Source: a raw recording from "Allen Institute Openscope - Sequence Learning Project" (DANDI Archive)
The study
Head-fixed mice on a running wheel passively watch three 2 s natural movie clips (A, B, C) while two-photon microscopy images four visual cortical areas at two depths each. Sessions with clips and grey screen in random order come before and after training sessions, in which A-B-C repeats for 50 min, followed by 20 min of random order. The collection was made to ask whether cortical neurons come to predict a learned sequence, and whether this is common to several areas.

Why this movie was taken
It is one excerpt of many, not chosen for its content, from the random-order part of a training session (one earlier training session on record), 58 min in. Awake male mouse 686381, 123 days old, Cux2-CreERT2;Camk2a-tTA;Ai93; primary visual cortex, 165 µm deep. GCaMP6f in upper-layer excitatory neurons brightens when a cell fires. Left: fluorescence. Right: the same field as dF/F against each pixel's median in this clip, 0% black to +41% white; flickering speckle is noise. 142 frames over 59.32 s (about 0.42 s apart, each averaging 4 raw frames), motion-corrected and smoothed; 1.2 µm per pixel. Stimuli change every 2 s from 0.8 s (grey at 2.8, 6.8, 8.8, 12.8, 18.9, 28.9, 38.9-44.9 and 50.9 s). The mouse runs at about 0-12 s and 21-24 s, otherwise little or not at all.

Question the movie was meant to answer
Which cells change in brightness, when, and is there any relation to the clips, grey screen or running?

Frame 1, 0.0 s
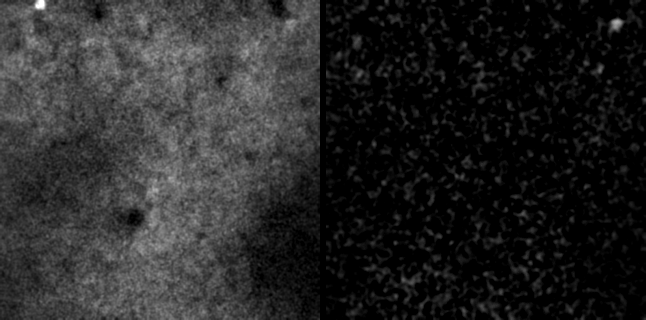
This is layer 2/3 of primary visual cortex in an awake mouse. Its excitatory pyramidal neurons receive input from thalamus, neighbouring neurons and higher visual areas, while local inhibition, unlabelled here, keeps firing sparse. When a neuron spikes, calcium enters through voltage-gated channels and GCaMP6f brightens within a fraction of a second, then fades over somewhat longer, so each frame blurs together several spikes. In mouse V1 generally, running raises the gain of many neurons. The experiment asks whether clips, grey screen or running drive particular cells, and whether training leaves expectations in the circuit; one short random-order excerpt can only hint at the latter.

The tissue signal is mostly diffuse, probably neuropil (intermingled dendrites and axons) with few resolvable cell bodies. Small dark gaps are probably blood vessels in cross-section, and the broad dim zones probably lie beneath surface vessels that absorb light.

The mouse is running, yet the population is largely quiet. One soma-sized spot near the far upper corner stands clearly above its median, probably a neuron that has just fired; a weaker spot below it is less certain. The brightest object, at the opposite upper edge, shows no dF/F rise, so its brightness reflects high baseline fluorescence rather than activity now. The central close-up shows only noise-like speckle.

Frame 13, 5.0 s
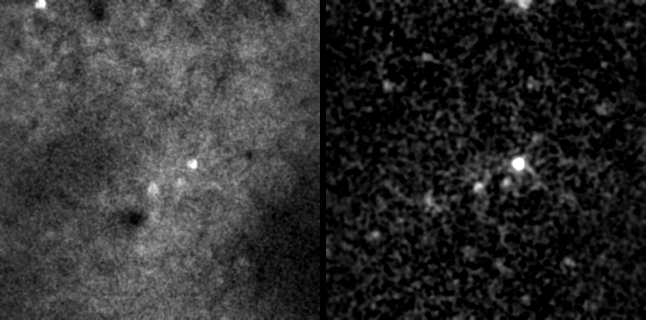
Clip A drives one neuron at the same late moment of two successive showings. The neuron imaged firing at the start has faded by 0.4 s, when a cell at the lateral edge is already rising, 1.6 s into the first A. It peaks around the change to the second A at 0.8 s and is much weaker by 1.7 s, then is strong again at 2.5 s, 1.7 s into the clip, and stays bright at 3.4 s, so its firing may briefly outlast the clip. In mouse V1, neurons respond to natural movies in sparse, well-timed episodes (PMC8397750), and this cell probably does the same. A neighbour nearer the upper corner fires only in grey, and by 4.2 s both are silent.

A different group then fires at the very end of grey. At 4.6 s a central soma is already very bright, with several weaker cells scattered around the central vessel and a rise in diffuse dF/F. Spontaneous firing is likeliest, though frame blur leaves some doubt because clip C starts at 4.8 s. At 5.0 s the central soma is still strong, two neighbours show weakly, and a neuron at the very upper edge begins to brighten.

The mouse runs throughout, so running alone cannot explain this timing.

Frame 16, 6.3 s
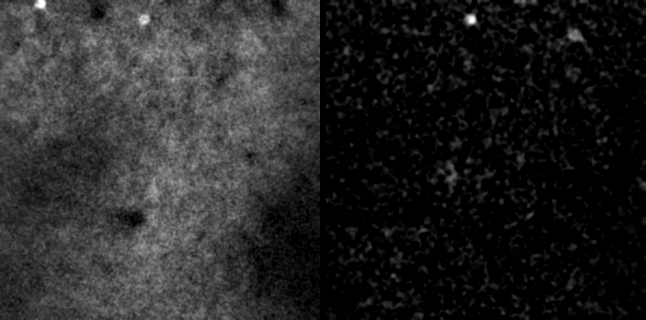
Activity passes from cell to cell within clip C. The strong central neuron, lit since the end of grey, fades stepwise from 5.0 s and is silent by 6.3 s, as expected when firing stops and calcium is pumped out; its two weaker neighbours drop out almost at once. A neuron at the very upper edge, already rising at 5.0 s, peaks at 5.5 s and then fades. A second neuron just inside it flares by 5.5 s, stays strong at 5.9 s and is decaying at 6.3 s. Another soma, beside the central vessel, appears only at 5.9 s, suggesting a very brief burst.

In mouse V1 generally, neurons fire at particular moments of natural movies as features cross their receptive fields, so this staggered order probably follows changing clip content, though spontaneous firing remains possible.

Diffuse dF/F peaks near +9% at 5.5 s and falls below its median by 6.3 s, before grey begins and with the mouse still running. The tissue texture does not change measurably, so neuropil input probably follows the clip's early content and then wanes, rather than the focus shifting. Visually driven neuropil responses are well known in this layer (PMC5519560).

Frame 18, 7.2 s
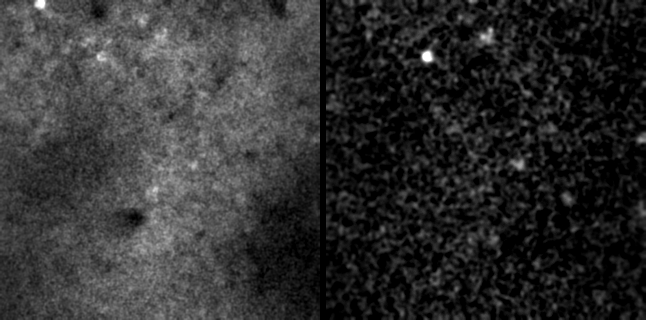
The active set turns over around the switch to grey at 6.8 s. The upper-edge neuron that was decaying at 6.3 s is back at baseline by 6.7 s, while a neuron in the far upper area holds its signal until 6.7 s and is gone by 7.2 s. At 7.2 s a different upper-layer soma flares from near baseline within one frame, probably a burst of spikes. A weaker, irregular source nearby and a few faint spots toward the centre and lateral edge join it, one of them at the central neuron active at 4.6-5.9 s.

Diffuse dF/F is lowest at 6.7 s, in the clip's last moments, then rises by over 10 percentage points across the field about 0.4 s into grey. Small structures brighten with it, yet the overall tissue texture is unchanged, so a focus shift is unlikely. Neuropil and several somas therefore probably rise together. Many V1 neurons respond to offset or luminance change, so a response to the transition is possible; so is a spontaneous population event like the one at 4.6 s.

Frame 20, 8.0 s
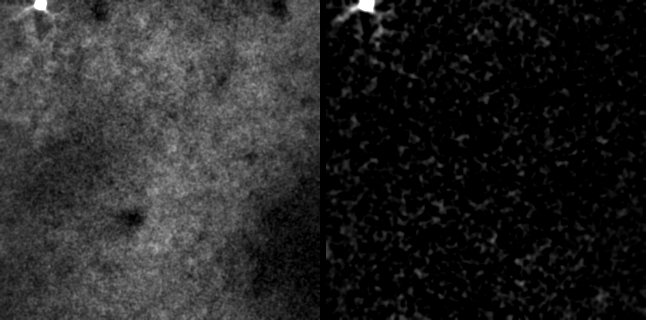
A neuron that had been silent but bright now fires strongly in mid-grey. The high-baseline cell at the upper edge shows no clear dF/F rise at 7.6 s, yet by 8.0 s its soma exceeds the display range and several processes stand out for tens of micrometres around it. These are probably proximal dendrites, where calcium enters as spikes travel back from the soma during an intense burst. The fast onset fits spiking, and a focus shift is unlikely because the rest of the field stays dim. Its high resting fluorescence could mean heavy indicator expression or raised resting calcium, so it may not be typical.

It fires over a second after grey began, with the mouse still running. A delayed offset response, a running-related input or spontaneous bursting all remain possible.

The soma that flared at 7.2 s weakens at 7.6 s and is silent by 8.0 s, as expected after a brief burst. The fainter spots and most of the diffuse rise vanish within one frame without a measurable change in tissue texture, so they probably belonged to the same short population event or transition response.

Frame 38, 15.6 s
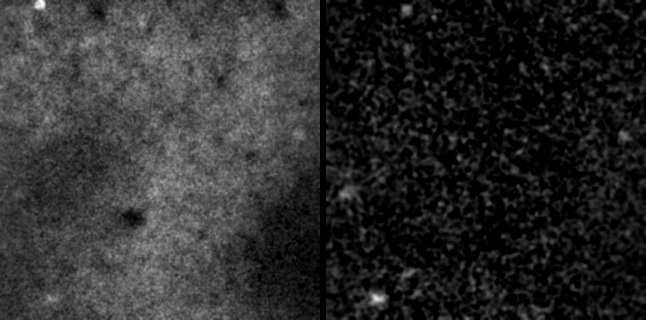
The upper-edge neuron winds down from its intense grey-period burst. Its processes have faded by 8.4 s while its soma stays very strong to 9.7 s, is weak at 10.1-10.9 s and near baseline by 11.8 s. That is slow for GCaMP6f, so firing probably continued, or a heavy calcium load cleared slowly; thin dendrites usually clear calcium faster than the soma.

One neuron beside the lateral dim zone rises at 8.8 s, is strong at 9.3-9.7 s and gone by 10.5 s, although grey simply continued past 8.8 s. That favours spontaneous or running-related input over a visual transition.

Clip A then recruits neurons at familiar moments. A small upper cell on the opposite lateral side fires at 11.4 s, 0.6 s into A, as it did more weakly at 1.3 s. The lateral-edge neuron is very bright at 12.6 s, just before A ends, and fades at 13.0 s in grey; this is its third late-A burst, now as running stops. The first clip B brings weak spots at 15.1 s, two of them somas far apart, and another set at 15.6 s with one clear soma at the opposite lower side.

Diffuse dF/F drops through this A, as it did in the one from 0.8 s, which suggests clip-linked neuropil. It also rises in grey at 9.3 and 14.3 s, so clips are not its only source.

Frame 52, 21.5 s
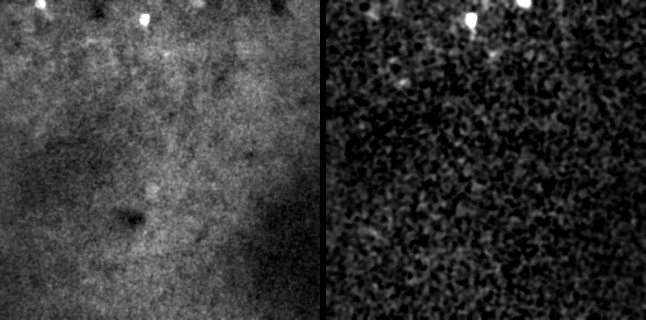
Two upper-edge neurons now fire early in every clip C so far, strong evidence of a repeatable visual response. The very-edge neuron brightens at 17.2 s and the upper-edge soma at 17.7 s, 0.4 and 0.9 s into C with the mouse still. In the next C they return in the same order, at 21.0 and 21.5 s, as they did at 5.0-5.5 s. Running resumes around 21 s, and the very-edge signal is larger then than at 17.2 s, so arousal may raise the gain of a response that does not require running. A short process below the upper-edge soma at 21.5 s is probably a dendrite.

Clip B, just before, recruits other cells late. The lower-side soma is silent by 16.4 s, when a neuron beside the large dim zone flares 1.6 s into B, and at 16.8-17.2 s a cell beside the opposite dim zone is very bright as B gives way to C. Drive by B's last moments or by the change cannot yet be separated for it.

In grey, with the mouse still, no soma stands out at 19.4 or 20.6 s, unlike the bursts seen in grey while it ran.

Diffuse dF/F also rises early in each C, with unchanged tissue texture, so clip-driven neuropil is the likeliest reading.

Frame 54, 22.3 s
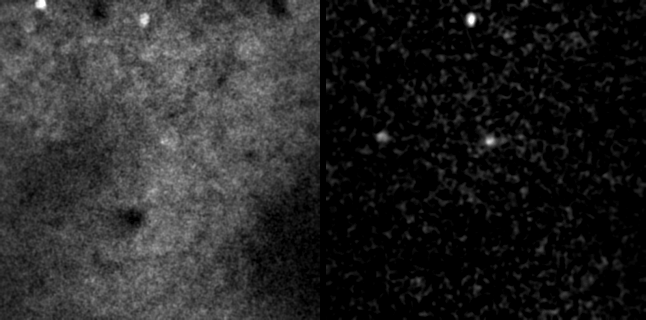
Firing again passes between neurons within clip C while the mouse keeps running. The upper-edge neuron stays very bright through 21.9 s and is only beginning to fade at 22.3 s, while its neighbour at the very edge loses about two thirds of its signal within a frame, so the two are not locked together. The short process below the soma also fades first, as expected if a thin dendrite clears calcium faster. A neuron on the lateral side flares from baseline at 21.9 s and is already decaying at 22.3 s, probably after one brief burst; it rose faintly at the same moment of C at 5.9 s. A weaker spot near the central vessel appears only at 21.9 s, then a different central neuron lights up at 22.3 s.

The vessel-side spot matches the position of the cell seen at 5.9 s, again about 1 s into C and just after the upper-edge neuron. That suggests a repeated order. The cell was not clearly active in the C that began at 16.8 s, when the mouse was still, so running may help recruit it, or it may simply be unreliable.

Diffuse dF/F falls sharply by 22.3 s with clip and running unchanged, as at 6.3 s, and the tissue texture is unaltered. Neuropil input probably wanes at this point of C.

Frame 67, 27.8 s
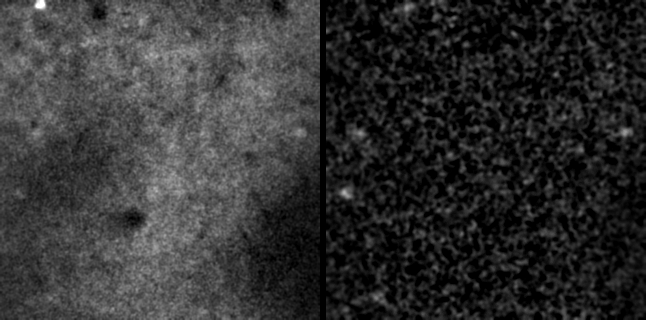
Clip A ends and clip B begins with different neurons whose signals overlap. The third clip C's cells fall silent by 23.1 s, and an upper lateral cell is clear at 24.0 s as running ends. The lateral-edge neuron rises at 24.4 s and is very bright at 24.8 s, in the last moments of A as in each earlier A. It is still bright at 25.2 s, when two other, well-separated somas flare about 0.3 s into B. The same two brightened weakly 0.3 s into B at 15.1 s, so B's onset probably drives them, and the mouse is now still. All three are silent or nearly so by 26.1 s, which fits brief bursts.

The late-B neuron beside the large dim zone follows weakly at 26.1-26.5 s. At 26.9 s the cell beside the opposite dim zone flares as B gives way to a second B, as it did at 16.8 s when C followed; it is weak by 27.3 s. At this second onset only one of the two early-B cells shows, faintly. Adaptation to the repeat could explain that, or simple unreliability.

The upper-edge neuron shows no clear signal in A or either B, consistent with selectivity for C. Diffuse dF/F falls at the end of A and rises during each B, so it appears to follow the clips.

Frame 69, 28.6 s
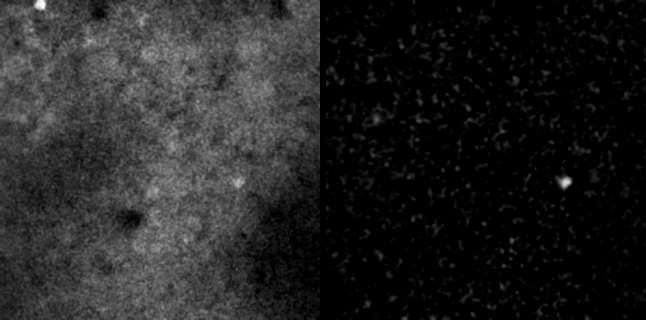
One neuron fires a strong, isolated burst late in clip B with the mouse still, so the population stays sparse even under continuing visual input. A soma beside the large dim zone rises from baseline at 27.8 s to beyond the display range at 28.2 s, and is still strong but fading at 28.6 s, as expected if spiking has slowed or stopped. It flares about 1.3 s into B. The same cell fired 1.6 s into B at 16.4 s and, weakly, at 26.1-26.5 s in the B just before, so this moment of the clip probably drives it with variable strength.

Of the weak sources at 27.8 s, only one lateral spot persists and strengthens at 28.2 s, and it is gone by 28.6 s. It too had fired 1.2 s into B, at 16.0 s.

Diffuse dF/F falls by about 15 percentage points within one frame, before grey. It had risen through the middle of each B so far, and the tissue texture does not change measurably. Waning clip-driven neuropil is therefore likelier than a focus shift, and it needs no running.

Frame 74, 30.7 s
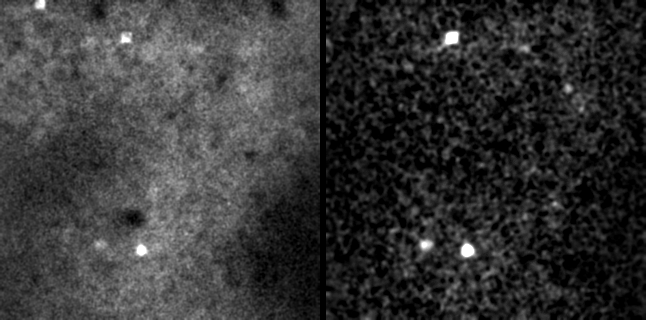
Firing now passes between neurons in grey while the mouse sits still, so this population needs neither a clip nor running to burst. That corrects the impression from 19.4-20.6 s that grey bursts accompany running. The late-B neuron is silent by 29.0 s, when a cell beside the opposite dim zone flares as B gives way to grey; it fades at 29.4 s. The same cell fired as B ended at 16.8 s, before C, and at 26.9 s, before another B. It therefore follows the end of B whatever comes next, through B's final content or its offset.

An upper soma then rises sharply by 29.9 s and stays very bright to 30.7 s, so it probably spikes repeatedly. Its upper neighbour peaks at 30.3 s and is much weaker by 30.7 s. One of the early-B cells, at the lower side, is active at 29.9-30.3 s without its partner, so it also fires without its clip. It goes quiet as a different nearby cell appears, and a soma below the central vessel grows from weak to intense.

These staggered onsets, about 1-2 s into grey, suggest spontaneous or delayed activity. Diffuse dF/F climbs to about +12% at 30.7 s, the highest so far, with no measurable change in tissue texture, so neuropil and somas probably share an internal fluctuation.

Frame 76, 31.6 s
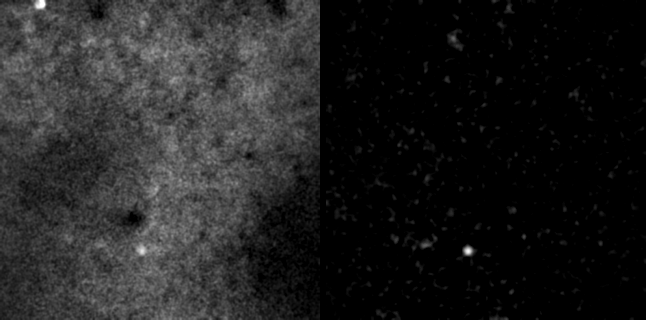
The grey-period bursts die out across the switch to clip A at about 30.9 s, and the clip recruits no clear new soma in its first 0.7 s. The small cell that fired early in previous A clips is at most faintly raised, so clip onset is not a reliable trigger in this plane. The lower-side neuron drops out by 31.1 s, along with the weak lateral spots. The upper soma is still very bright then but leaves only a faint, irregular trace by 31.6 s. The soma below the central vessel stays intense through 31.1 s, so it probably kept spiking longest, perhaps into the clip, and is fading at 31.6 s as its calcium is cleared.

Diffuse dF/F collapses by about 16 percentage points between 31.1 and 31.6 s, early in the clip with the mouse still, as the last grey-period somas stop firing. The finer tissue texture, away from the active cells, does not change measurably. The collapse is therefore more likely the end of a spontaneous population event, with the neuropil falling together with the somas, than a shift of focus.

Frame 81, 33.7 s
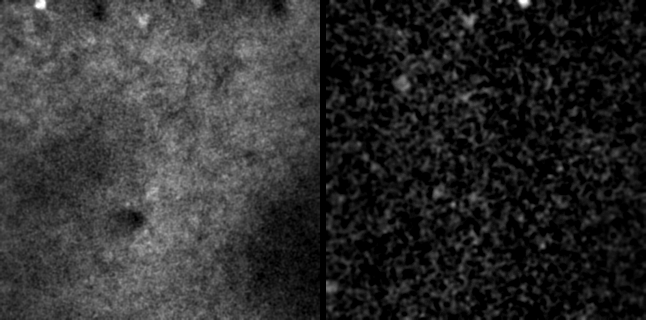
Clip A and then clip C each recruit their own neuron again, with the mouse still. The soma below the central vessel is near baseline at 32.0 s, so its spiking has stopped, apart from a faint return at 32.4 s. One lateral neuron flares at 32.4 s. At 32.8 s the lateral-edge neuron fires in the last moments of A, as in every A so far, but more weakly than while the mouse ran; higher gain during running could explain that, though so could ordinary variability. Each lasts about one frame, as expected of brief bursts.

By 33.2 s, about 0.3 s into C, the neuron at the very upper edge is intensely bright. At 33.7 s it remains strong as its weaker neighbour just inside it appears, in the same order as at 5.0, 17.2 and 21.0 s. This is the pair's fourth C response in four showings. Running is therefore not needed, though the inner neuron fires weakly this time.

Diffuse dF/F dips to about -10% at the end of A and rises to about +7% in C, repeating its earlier course in both clips. That supports clip-driven neuropil.

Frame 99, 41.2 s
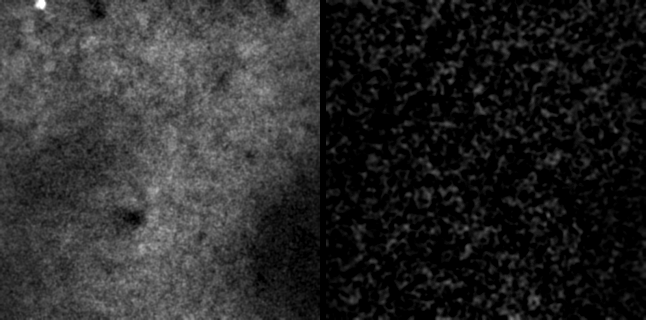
Clips B and C replay their own sequences of neurons with the mouse still, the clearest sign so far that content drives firing. As B starts at 34.9 s the early-B pair brightens, one soma by 34.9 s and the lower-side one weakly at 35.3 s. The neuron beside the large dim zone fires at 36.2 s, 1.3 s into B, and the cell beside the opposite dim zone at 37.0 s, as B gives way to C. At 37.4 s, 0.5 s into C, the very-edge neuron and its weaker neighbour are active together for the fifth C in a row. Cells that respond at fixed moments of a natural movie, with variable strength, are typical of mouse V1 (PMC8397750).

An upper lateral neuron is intense at 38.7 s, just before grey, so late-clip drive or spontaneous firing fits better than an offset response.

About 1.1 s into grey, two other somas are very bright and weaker cells join them, as in earlier grey bursts; one of the two was also strong in grey at 29.9-30.7 s. All are silent by 41.2 s, and grey continuing past 40.9 s evokes no obvious firing in that frame.

Diffuse dF/F rises in mid-B and early C and falls late in both, as before, which favours clip-driven neuropil.

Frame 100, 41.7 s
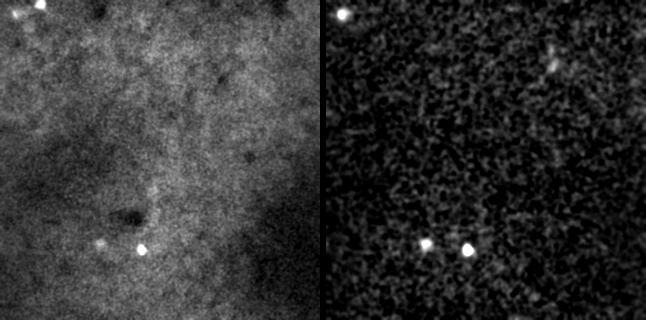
Three neurons burst within one frame deep into the long grey period, with the mouse still, so this firing probably comes from within the brain rather than from the screen. Two somas below the central vessel, about 50 µm apart, and one near the far upper corner, nearly 300 µm away, rise from baseline to beyond or near the display limit. Diffuse dF/F rises with them by about 7 percentage points while the tissue texture stays unchanged, so the surrounding neuropil probably takes part. The grey screen simply continued past 40.9 s, and an offset response would be very late, about 2.8 s after the last clip ended.

In mouse cortex generally, quiet wakefulness brings spontaneous fluctuations in shared input, and V1 neuropil fluctuates coherently over hundreds of micrometres (PMC5519560), which could make distant cells fire together. However, each frame spans about 0.4 s, so chance overlap is also possible. A weaker, elongated source on the opposite upper side may be part of a cell or dendrite.

The two vessel-side somas are the same pair that brightened together in grey at 30.7 s, when diffuse dF/F also peaked. Their second joint burst makes shared input more likely, through a common source or a connection between them.

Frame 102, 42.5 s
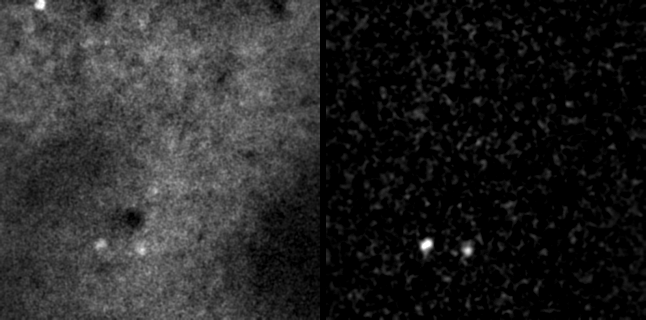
The three neurons that burst together in grey now go separate ways, so any shared input probably only started or overlapped their firing. The far upper corner neuron is much weaker by 42.1 s, which fits a brief burst. The vessel-side soma nearer the lateral side strengthens at 42.1 s, so it probably kept spiking, and is still strong at 42.5 s. Its partner stays beyond the display range at 42.1 s but is much weaker by 42.5 s, probably as spiking stops and calcium is cleared. The weak elongated source is gone by 42.1 s, when another small upper-lateral source appears for that one frame.

Diffuse dF/F drops by about 9 percentage points at 42.5 s with grey unchanged and the mouse still, so such collapses need neither a clip nor a change on the screen. The tissue texture away from the active cells is not measurably altered. The neuropil therefore probably quietens as the burst ends, as it did at 31.6 s, although a small focus shift cannot be ruled out from one frame.

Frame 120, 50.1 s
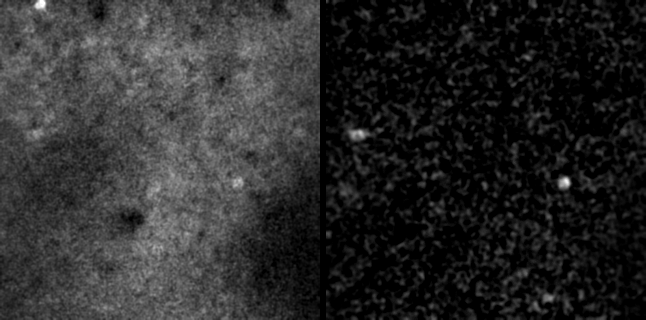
Firing in long grey peaks and falls quiet, then clips A and B bring back the neurons that fired in them before. At 43.8 s, still in grey with the mouse still, the high-baseline upper-edge neuron and a soma beside the central vessel are both intense, with two small sources nearer the upper edge that could be dendrites or other cells. The upper-edge cell also burst in grey at 8.0 s, so its bursts do not need running. The vessel-side soma lies about 10 µm from the one seen at 5.9 and 21.9 s, so it is probably a different neighbour. Both intense cells are quiet by 45.0 s.

A starts at 44.9 s. An upper-lateral soma fires at 46.3 s, late in A, as it did at 24.0 s, and the lateral-edge neuron follows more weakly at 46.7 s. B then runs twice. The early-B pair brightens at 47.1-47.5 s, the neuron beside the large dim zone at 48.4 s, and the cell beside the opposite dim zone at 48.8-49.2 s, as the first B ends. In the second B the early pair barely responds, perhaps through adaptation, but the neuron beside the large dim zone fires again at 50.1 s with a weak lateral companion. The upper-edge pair that prefers C stays quiet through A and almost so through both B clips.

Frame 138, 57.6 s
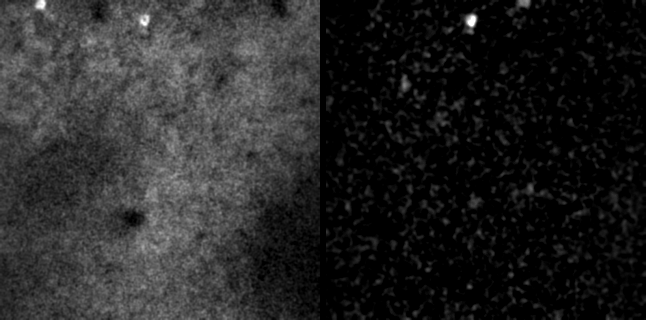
The upper-edge pair fires again in both clip C showings of this interval, so it has now responded in all seven, running or still. In the first, at 52.9 s, the very-edge neuron is intense at 53.4 s and halved by 53.9 s, while its neighbour is only weakly raised. In the second, the very-edge neuron is bright at 57.2 s, and at 57.6 s, 0.7 s into C, it is weaker while the upper-edge soma is intense, with a dim centre in the raw signal that probably marks a nucleus excluding GCaMP6f. The order is thus reliable but the strengths vary, as expected of separate cells driven at slightly different moments. Both are absent at 55.1 and 56.4 s, in A.

Other clip-linked cells repeat too. The late-B neuron peaks at 50.5 s, and the end-of-B cell is very bright at 50.9 s, again into grey. Near the end of A the lateral-edge neuron fires at 56.8 s, as in every earlier A.

Between them, in grey, a soma below the central vessel is bright at 51.7-52.2 s, and the high-baseline neuron bursts at 52.2 s, 1.3 s after grey began, its third grey burst.

Diffuse dF/F collapses late in A at 56.4 s, as in previous A clips.

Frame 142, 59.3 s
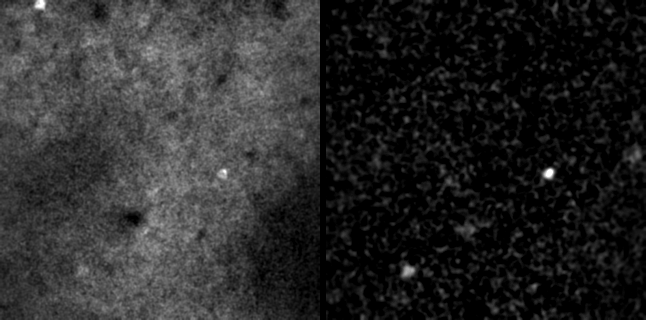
The active set turns over once more as clip C gives way to clip B, with the mouse still. The upper-edge neuron's burst ends: its signal is much reduced at 58.1 s and near baseline by 58.5 s, as its calcium clears, while its edge neighbour drops out first. A weak source just above the central vessel appears only at 58.5 s, perhaps a brief, small burst.

A lateral neuron rises at 58.9 s, as B starts, and is very bright at 59.3 s, when a lower-side soma joins it. They are the pair seen just after B began at 15.1, 25.2, 35.3 and 47.1 s, so onset drive is the likeliest cause. Diffuse dF/F rises too, as in the earlier B clips.

Overall, sparse bursts occur in clips and grey, running or still, but many are not random. Separate neurons mark early and late B, the end of A, and early C, at nearly the same moment in each showing. Others fire only in grey. The end-of-B cell fired whether C, B or grey followed, and the early-B pair showed at most a faint signal when grey or C came after A. That gives no sign of learned expectation, though one short excerpt cannot exclude it.

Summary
Layer 2/3 pyramidal neurons in V1 integrate thalamic, local and feedback input, while inhibition generally keeps their firing sparse. Spikes admit calcium and brighten GCaMP6f, so each flash reports a burst, blurred over 0.4 s or more.

Only a few somas were active at a time, and the active set turned over within a second or two. Much of that turnover repeated with the clips. A lateral-edge neuron fired in the last 0.5 s of A (2.5, 12.6, 24.8, 32.8, 46.7, 56.8 s). Two neurons fired just after B began (25.2, 47.1, 59.3 s), one 1.2-1.6 s into B (16.4, 28.2, 36.2, 48.4, 50.5 s) and one as B ended (16.8, 26.9, 29.0, 37.0, 48.8, 50.9 s). An upper-edge pair fired early in C, last at 57.6 s. Other cells burst in grey, including a high-baseline neuron with its probable dendrites (8.0 s) and three somas within one frame (41.7 s). Diffuse signal also followed the clips, and rose with several grey bursts.

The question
The movie largely answers this. Clips: one or both upper-edge cells were active in all seven C showings (5.5, 17.7, 21.5, 33.2, 37.4, 53.4, 57.6 s), with no comparable signal in A, B or grey. The lateral-edge, late-B and end-of-B cells were as consistent for their clips, with variable strength. This is far more regular than shuffled clip labels give. Grey: it neither silences the population nor recruits one fixed set (8.0, 29.9-30.7, 41.7 s). Running: it is not required, but the very-edge C response was 59-76% while running and 26-51% still, and the late-A response 86-101% against 20-45%. That fits higher gain, but there were few showings and running came early. Expectation: the end-of-B cell fired alike before C, B or grey, so no learned prediction is evident, though it cannot be excluded.

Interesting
1. Two neighbouring somas below the central vessel burst together in grey at 30.7 and 41.7 s, each time with a field-wide diffuse rise. A shared internal fluctuation or a connection between them could recruit them. Confidence is high for firing without a clip, moderate for common input. Faster imaging of long grey periods, with pupil tracking and shuffled-time controls, would test it.

2. The brightest resting neuron burst in grey at 8.0, 43.8 and 52.2 s, about 1 s after a grey onset, but not in most grey periods. It may express more indicator, carry raised resting calcium or be unhealthy. Epileptiform events were rare in this genotype (1 of 7 mice, PMC5604087). Confidence is high that it fired, low about the cause. Calcium-independent reference imaging and targeted electrophysiology could separate these.

3. Diffuse signal peaked about 0.5 s into C and 1 s into B, and fell by the end of A; another V1 recording of this mouse, 14 days later, showed a similar course. Tissue texture did not change with it, so clip-driven neuropil is likelier than focus shifts. Stray screen light cannot be the only source, because it also swung in unchanging grey (41.7-42.5 s). Confidence is moderate; a calcium-independent red marker would decide.

